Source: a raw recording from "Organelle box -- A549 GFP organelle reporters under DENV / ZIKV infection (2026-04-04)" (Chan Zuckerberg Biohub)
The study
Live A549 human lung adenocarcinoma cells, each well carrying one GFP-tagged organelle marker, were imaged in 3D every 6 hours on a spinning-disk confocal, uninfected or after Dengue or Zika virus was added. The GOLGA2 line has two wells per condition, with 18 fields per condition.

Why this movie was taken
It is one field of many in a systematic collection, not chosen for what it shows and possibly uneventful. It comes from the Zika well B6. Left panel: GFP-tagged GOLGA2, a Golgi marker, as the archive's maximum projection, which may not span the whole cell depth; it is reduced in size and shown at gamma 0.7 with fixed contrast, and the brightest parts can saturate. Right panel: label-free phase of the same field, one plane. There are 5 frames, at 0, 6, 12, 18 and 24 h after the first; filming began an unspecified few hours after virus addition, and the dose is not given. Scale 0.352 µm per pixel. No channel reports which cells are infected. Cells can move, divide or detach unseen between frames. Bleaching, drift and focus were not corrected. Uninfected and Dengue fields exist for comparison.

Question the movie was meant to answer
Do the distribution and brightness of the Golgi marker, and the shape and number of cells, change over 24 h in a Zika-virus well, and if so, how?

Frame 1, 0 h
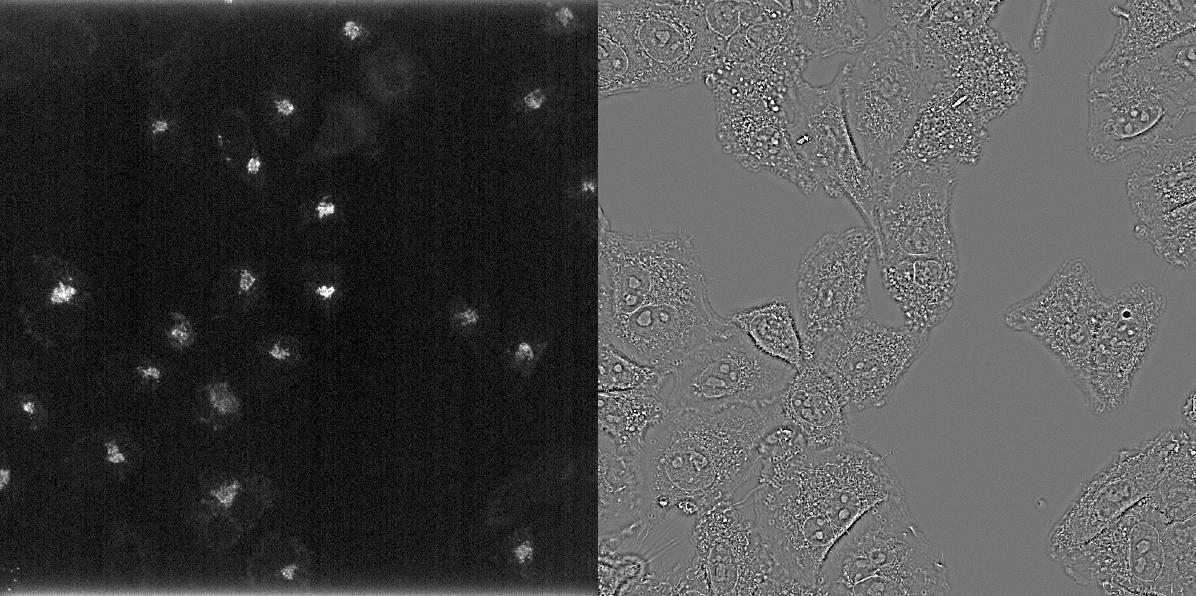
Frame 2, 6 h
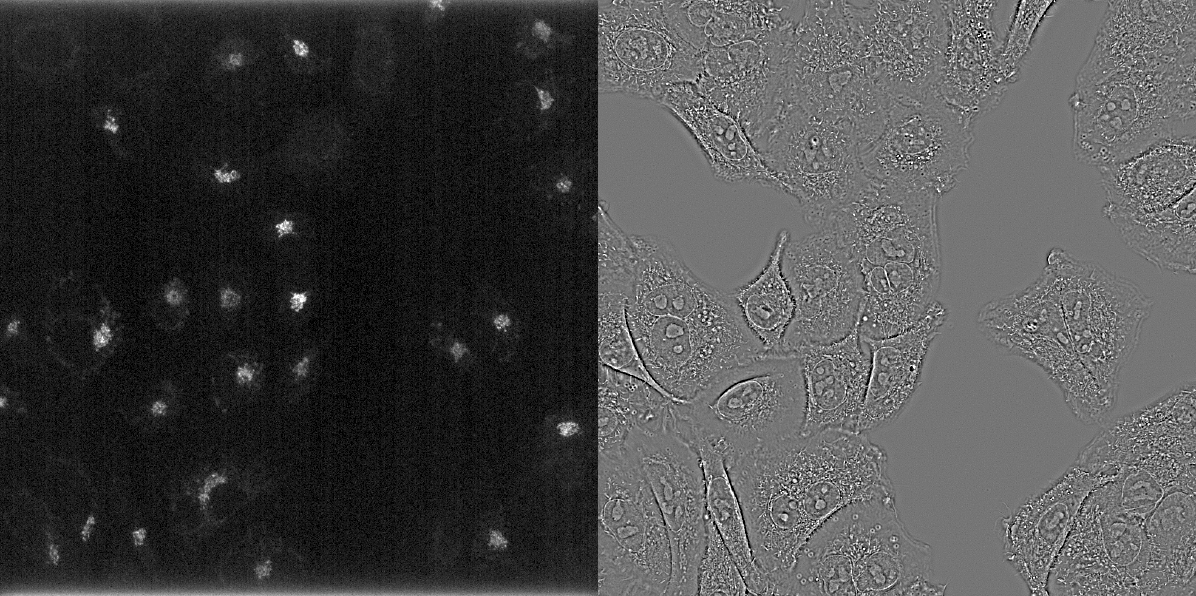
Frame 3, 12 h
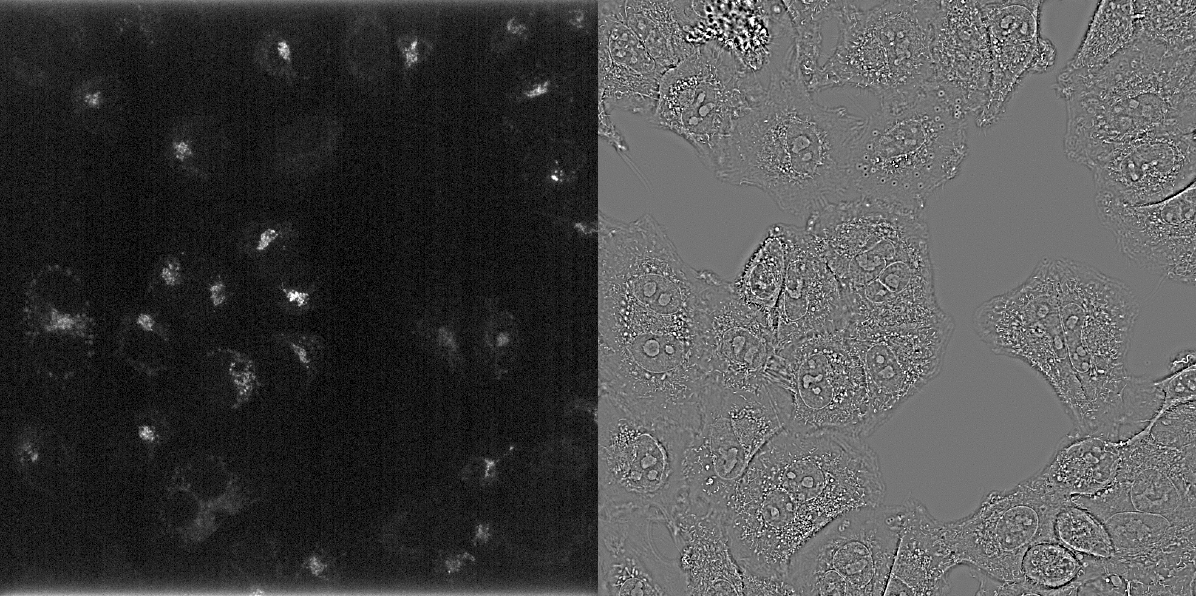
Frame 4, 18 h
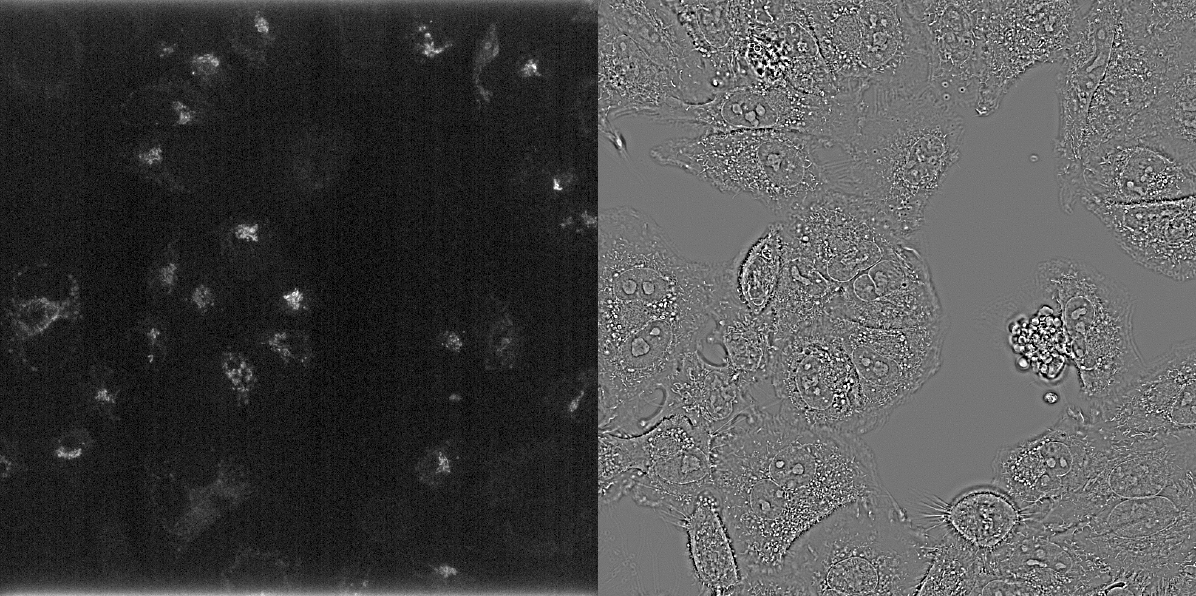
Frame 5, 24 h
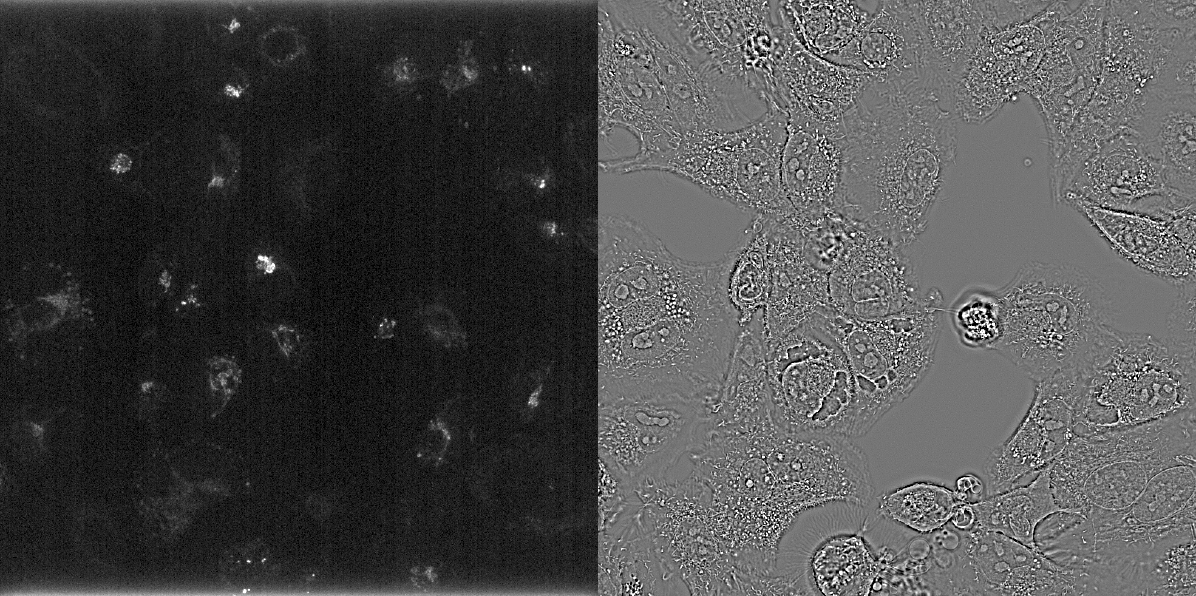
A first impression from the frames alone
Golgi opens into separate pieces up to 12 h before large perinuclear vacuoles appear, in two touching cells. Seen: one cell has a crescent of separate GOLGA2 pieces at 12 h and a broad mesh at 18 h. Its neighbour has a loose Golgi by 18 h. Both have large clear vacuoles curved around the nucleus at 24 h. Known: Zika can swell the ER into vacuoles and can disperse GM130. Inference: Golgi opening could be an early readout of a cell heading for vacuolation, and the adjacency could reflect local spread, sister cells or shared stress. No reporter shows infection.

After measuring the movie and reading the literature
Golgi opens before vacuoles in two cells
In two touching cells of a Zika-virus well the Golgi spread out 6 to 12 hours before large clear vacuoles were seen, in one cell around a round body that looks like a known Zika virus factory, but most cells with an equally open Golgi made no such vacuoles in the time filmed.

The first reader's sequence is there, in 2 of 2 cells named. The left cell (A) has a compact Golgi at 6 h, separate pieces at 12 h and a broad mesh at 18 h; its neighbour (B) loosens by 18 h. Both hold large clear vacuoles against the nucleus at 24 h. The Golgi's radius goes from 2.6 to 4.7 µm in A between 6 and 12 h, and from 2.3 to 3.9 µm in B between 6 and 18 h, while a compact neighbour does not change. A's signal is redistributed, not lost. Defocus and bleaching do not explain this, though flattening of the cell may add to the projected spread.

The claim that opening foretells vacuoles came out against. Of 3 open Golgi objects at 12 h in this field only A vacuolated by 24 h; of 6 at 18 h only A and B did. A's Golgi was also broad at 0 h, before becoming compact. A Dengue pair of plausible identity got small vacuoles without clear prior opening. Filming ends at 24 h, so later vacuoles are possible. Adjacency of one pair tells nothing about spread or kinship.

What was missed is a likely cause of the opening. In A, a round granular zone dents the nucleus at 18 h and is a disc at 24 h, with Golgi signal at its rim and centre. By unblinded eye about 5 of 23 open Golgi objects in three Zika fields border such a zone, against 0 of 7 in two uninfected fields and 0 of 10 in one Dengue field; only 1 of the 5, A, has large vacuoles. This resembles the published Zika viroplasm, an inclusion of remodelled ER that GM130 surrounds or enters (PMC8699624, opened). The shape is seen; infection, viroplasm and vacuole origin are untested, because no viral, ER or lysosome marker was imaged.

In the wider fields, dim open Golgi objects go from 3 of 70 to 23 of 96 in three Zika fields and from 1 of 33 to 1 of 73 in two uninfected fields. The groups do not differ at 12 h, and without the brightness limit one Dengue field resembles Zika at 24 h (6 of 33, 19 of 96). The cut-off was chosen afterwards, and fields are few.

Golgi dispersal and vacuolisation in Zika infection are both known. What may be new is only their order within a living cell, in two cells at 6 h steps. Hourly imaging with an ER-lumen marker and a final Zika envelope stain would test it; vacuoles arising as often from cells with a compact Golgi would refute it.

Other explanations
1. General stress or dying cell that opens its Golgi and then vacuolates, no viroplasm: about 0.2. For: deaths are common in the Zika fields. Against: disc geometry in A.
2. Normal Golgi variation from spreading, migration or cell cycle, coinciding with later vacuoles: about 0.15. For: A was broad at 0 h; A flattened between 6 and 12 h; uninfected Rg >4 µm occurs in 4 of 73 objects at 24 h and 5 of 33 at 0 h. Against: B opens in sequence; Zika 19 of 96 at 24 h against 4 of 70 at 0 h.
3. Defocus, bleaching or display artefact: <0.05. Against: sharp pieces, A's conserved sum, unchanged neighbour. 
4. Vacuoles are swollen endosomes or lysosomes rather than ER: about 0.25, separate from the Golgi question; phase cannot tell.
5. Adjacency as spread, kinship or chance: cannot tell from 1 pair. A and B are already separate cells at 0 h.

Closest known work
Nearest: PMC8699624 (opened). Zika in SNB19 cells; GM130 goes from one contiguous unit to a dispersed structure at the surface and/or core of the viroplasm, in 100% of infected cells with mature viroplasms; bean-shaped nucleus; mature viroplasm in 23% at 12 h and 79% at 24 h. The caption of Figure 3g' suggests it shows this Golgi pattern (figure not seen). Same: geometry and broad timing. Differs: Golgi in fixed cells, other cell line, no hit for vacuoles, no single-cell order.
PMC8648732 (opened): Zika and dengue disperse GM130 in Vero E6, BHK-21 and mosquito cells, fixed at 48 h; no vacuole link found.
PMC9555206 (opened): vacuoles in 217 of 247 Zika-infected neural progenitors; cites ER-derived vacuoles and paraptosis-like death. PMC7508361 (opened): vacuolisation in Zika-infected myoblasts. Both cite Monel 2017, PMC5470047 (tried, not in the open collection).
PMC9640912 (opened): live single-cell dengue reporter with ER expansion; Golgi only proposed as a marker.
PMC8435300 (abstract only): Golgi barely visible by EM in Zika-infected glioblastoma cells.
Left as new: only the order of the two known changes within a living cell, in 2 cells.

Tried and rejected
Back-tracking other vacuolated cells: main cell C (vacuole, compact Golgi at 24 h, Rg 2.24) is a possible counterexample, but its 12 h identity is unsure and the automatic match at 18 h was wrong (94 px away). Vacuolated cells in ZIKV2_4 and ZIKV_7 move or die between frames; one ZIKV_7 clear space may be a gap between cells. In a Dengue pair of plausible but insecure identity Golgi was Rg 2.6-2.9 at 12-18 h, below my open cut-off, and many small vacuoles followed at 24 h: against a required prior opening.
Population tests: Rg Zika vs uninfected p=0.7 at 12 h, 0.005 at 18 h, 1e-5 at 24 h, so no group difference at 12 h; cells treated as independent, descriptive only. The open cut-off (Rg >3.3 µm, bright-end <320) was chosen after seeing the data, and its objects include fragments and debris. Rg >4 µm without a brightness limit: Zika 4/70 at 0 h, 20/92 at 18 h, 19/96 at 24 h; uninfected 5/33, 5/63, 4/73; Dengue 0/16 at 0 h, 6/18 at 6 h, 6/33 at 24 h. By this measure Dengue at 24 h is like Zika.
Median Golgi signal falls in uninfected fields too (90k to 62k, 94k to 61k; main 74k to 39k), so dimming is partly not viral.
Phase texture around A and B rises steadily and does not date vacuole onset.
Projection check: GFP is a maximum projection and phase one plane, so rim-and-core placement is in xy only. Cell flattening could widen a projected Golgi; it would not by itself produce the granular disc, which is in phase, but it may add to A's 6-12 h opening. The 6 h sampling hides the true order within an interval.

